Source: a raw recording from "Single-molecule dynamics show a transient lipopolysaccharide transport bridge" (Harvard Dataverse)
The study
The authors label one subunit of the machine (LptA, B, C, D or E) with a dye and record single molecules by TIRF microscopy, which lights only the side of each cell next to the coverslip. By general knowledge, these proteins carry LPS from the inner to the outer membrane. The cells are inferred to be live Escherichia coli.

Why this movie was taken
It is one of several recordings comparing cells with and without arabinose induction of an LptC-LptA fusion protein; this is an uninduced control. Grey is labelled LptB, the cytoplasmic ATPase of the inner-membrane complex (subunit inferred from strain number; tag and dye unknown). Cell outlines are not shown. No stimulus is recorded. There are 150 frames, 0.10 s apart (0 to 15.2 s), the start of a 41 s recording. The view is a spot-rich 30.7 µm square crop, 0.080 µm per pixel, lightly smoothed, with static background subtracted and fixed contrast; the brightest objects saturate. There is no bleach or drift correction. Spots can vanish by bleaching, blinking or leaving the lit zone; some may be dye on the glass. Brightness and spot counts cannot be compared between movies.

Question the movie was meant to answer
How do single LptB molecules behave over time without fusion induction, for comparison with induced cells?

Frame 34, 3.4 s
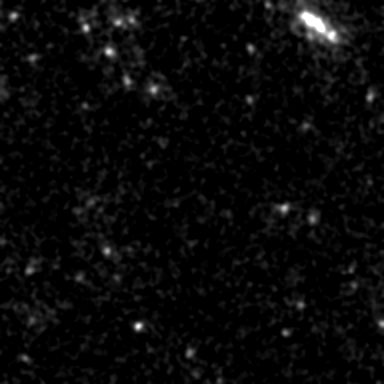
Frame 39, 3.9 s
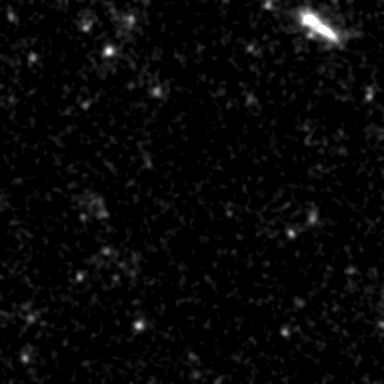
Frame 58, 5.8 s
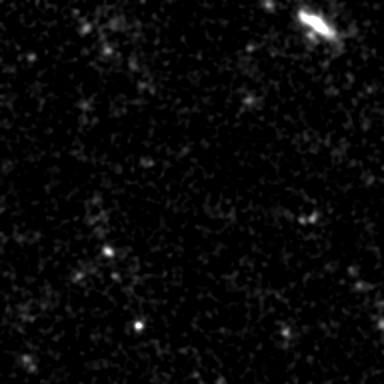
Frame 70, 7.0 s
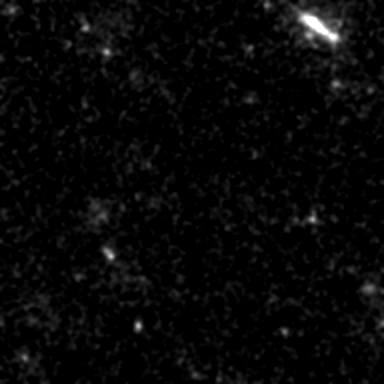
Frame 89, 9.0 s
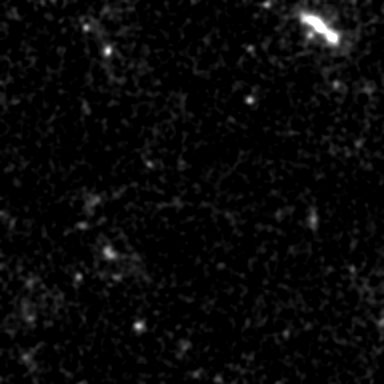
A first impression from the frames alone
LptB returns to the same corner site three times, with a hold about 0.8 µm away in between. Seen: compact LptB lies at one corner site at 3.4-3.9 s. It is at or within a few tenths of a micrometre of that site at 6.9-7.3 s, and within about 0.2 µm of it again from about 12.1 to 14.8 s. Between these visits it is compact about 0.8 µm away, from about 9.3 to 10.7 s. The notes described only the last two holds, as release and docking on a new site; the earlier visits make the final hold a return. Inference: one inner-membrane complex may hop between two fixed anchoring points, such as LptD-LptA sites in the outer membrane, or several complexes may use the same stable site. Alternatives are two stationary molecules that blink in turn, or dye on glass.

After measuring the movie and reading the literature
A transporter molecule stops, roams and re-stops nearby
In one event, a glowing spot that is probably one LPS-transport ATPase complex in a bacterium stopped, later stopped about 0.8 micrometres away, and then moved to stop again within about 0.1 micrometre of the first place, which is too few events and too large an offset to show that it re-used the same anchoring site.

Missing tests first: this movie has no cell outline, LptD channel or blinking control, so cause and anchoring partner are untested. The claim concerns one event in one movie.

LptB is the ATPase of the inner-membrane LPS transporter. A complex that diffuses and then stops may have been caught by something fixed in the envelope, such as a bridge to LptD. The reader proposed three returns to one corner site with a hold elsewhere in between.

The pixels support part of this. A compact spot sits at the site at about 3.3-3.9 s. At about 6-7.5 s a spot is near it but blurred, dim and wandering: movement, not a hold. At 9.5-10.8 s a spot is held 0.83-0.91 µm away, and from 12.4 to 15.0 s one is held near the first site again. So there are two holds there, not three.

Frames 90-93 and 113-122 catch the spot in transit. The sites are never bright together and amplitudes match (171, 160, 170). Two stationary blinkers are rejected. Dye on glass is unlikely: in three outlined movies only 3 of 60 mobile tracks lay clearly off cells, or 6 of 60 with a stricter mask. But no cell haze is seen in this corner, so a cell is inferred.

Is it the same site? The holds lie 91 nm apart, about 66 nm after reference correction. Steady spots measured the same way differ that much in only 7% of comparisons, from 2 of 6 spots. This leans against an identical anchor, though a cluster or a slightly moving anchor would fit. Is the return special? Random stops give it in 2-4% of cases and free diffusion in 1-2%, for a pre-chosen event. This one was selected after the fact from 131 dwells, and dark gaps of up to 2 s break molecular identity.

It does not clearly repeat. An automatic search recovered this event but gave no clean case in five other movies; candidates appeared only in two induced ones and were confounded. In the three other uninduced movies, 0 of 5 comparable pairs returned within 0.2 µm.

I commit to a labelled LptB complex switching between movement and holds in a cell (about 75%). Re-use of one exact anchor or cluster is about 25%. The nearest opened paper places LptD in islands of an immobile outer membrane, making re-use plausible but untested. The source's title states a transient bridge; the paper could not be read. The useful test is the full 41 s with LptD in a second colour: do LptB dwells recur on LptD islands more than on matched positions?

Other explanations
1. Two stationary molecules blinking in turn: rejected as the full account (5%), because the spot is seen moving between sites. Blinking may explain dark gaps.
2. Dye on glass: 5%. Against: transits and long mobile periods. For: no cell haze in this corner when empty (6.7 vs 56 in a hazy cell, 8.4 in an empty patch), no outline, crop edge cuts the region.
3. Different LptB molecules at different visits: about 50%. For: dark gaps at frames 40-60, 75-80, 84-89, 107-112. Against: never two at once, same amplitude; not decisive.
4. A random stop near the earlier one: about 55%. For: selection, and the 91 nm offset that only 7% of same-site comparisons reach. Against: single-event chance of 0.8-4.2%.
5. A loosely attached cell end or vesicle wobbling between glass contacts: about 10%; not excluded without outlines.
6. Drift: rejected; steady spots move under 0.1 µm, this one 0.8 µm.
Rivals 3 and 4 overlap and are compatible with the best explanation.
Projection, averaging, excerpting: TIRF images are 2D, so 0.1 µm proximity could hide separation around the cell curve. Smoothing and 2x enlargement cannot create 0.8 µm moves. The crop edge could hide part of the cell and of the track; the 15 s excerpt limits the count to one event. Centres come from single-frame fits, not from averaged images.

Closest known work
Nearest opened: PMC11912417 (passages): LptD in randomly distributed outer-membrane islands, OMPs and LPS immobile. Supplies a possible fixed site; LptB not tracked. Left as new would be LptB returning to one site, which is not established here.
PMC10842706 (source; could not be opened): by title, transient Lpt bridges.
PMC12498426 (passages): cites the source for LPS extending bridge lifetime in vivo.
PMC5147803 (passages): TonB and FepA confined in E. coli membranes (radii 0.27 and 0.18 µm); no two-stop hopping in the passages read.
PMC5078992 (passages): PBP1A molecules in mobile and immobile populations in E. coli; no site return in the passages read.
PMC8394669, PMC9320997 (not opened): methods for transient trapping.
PMC7060040, PMC4648588 (not opened): mobile/immobile switching in mammalian cells.

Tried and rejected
- Two static blinkers: rejected by visible transits.
- Drift: rejected. One reference (312,219) gave a failed late fit and was dropped.
- 'Three holds at one site': rejected; the middle visit is mobile.
- Identical site: went against the reading. 91 nm is reached in 7% of same-site comparisons.
- A-B-A search in six movies: recovers the known event (positive control). Others: other6 has neighbouring persistent spots and other5 a wanderer over about 0.5 µm; the two remaining other6 candidates sit in crowded cells or at a cell-edge cluster and were seen only in sampled frames; main (147,87) is crowded; main (83,223) has a clear B hold but a faint later return in haze.
- Pooled distances: 14 of 24 A-B-A pairs return within 4 px, but pairs share dwells, blinking inflates them and the filter is looser under 4 px. In the 3 other uninduced movies, 0 of 5 pairs returned within 0.2 µm (nearest 315 nm), which counts against a common behaviour.
- Not runnable: fixed-cell and glass controls, LptD colour, cell outline, remaining 26 s.

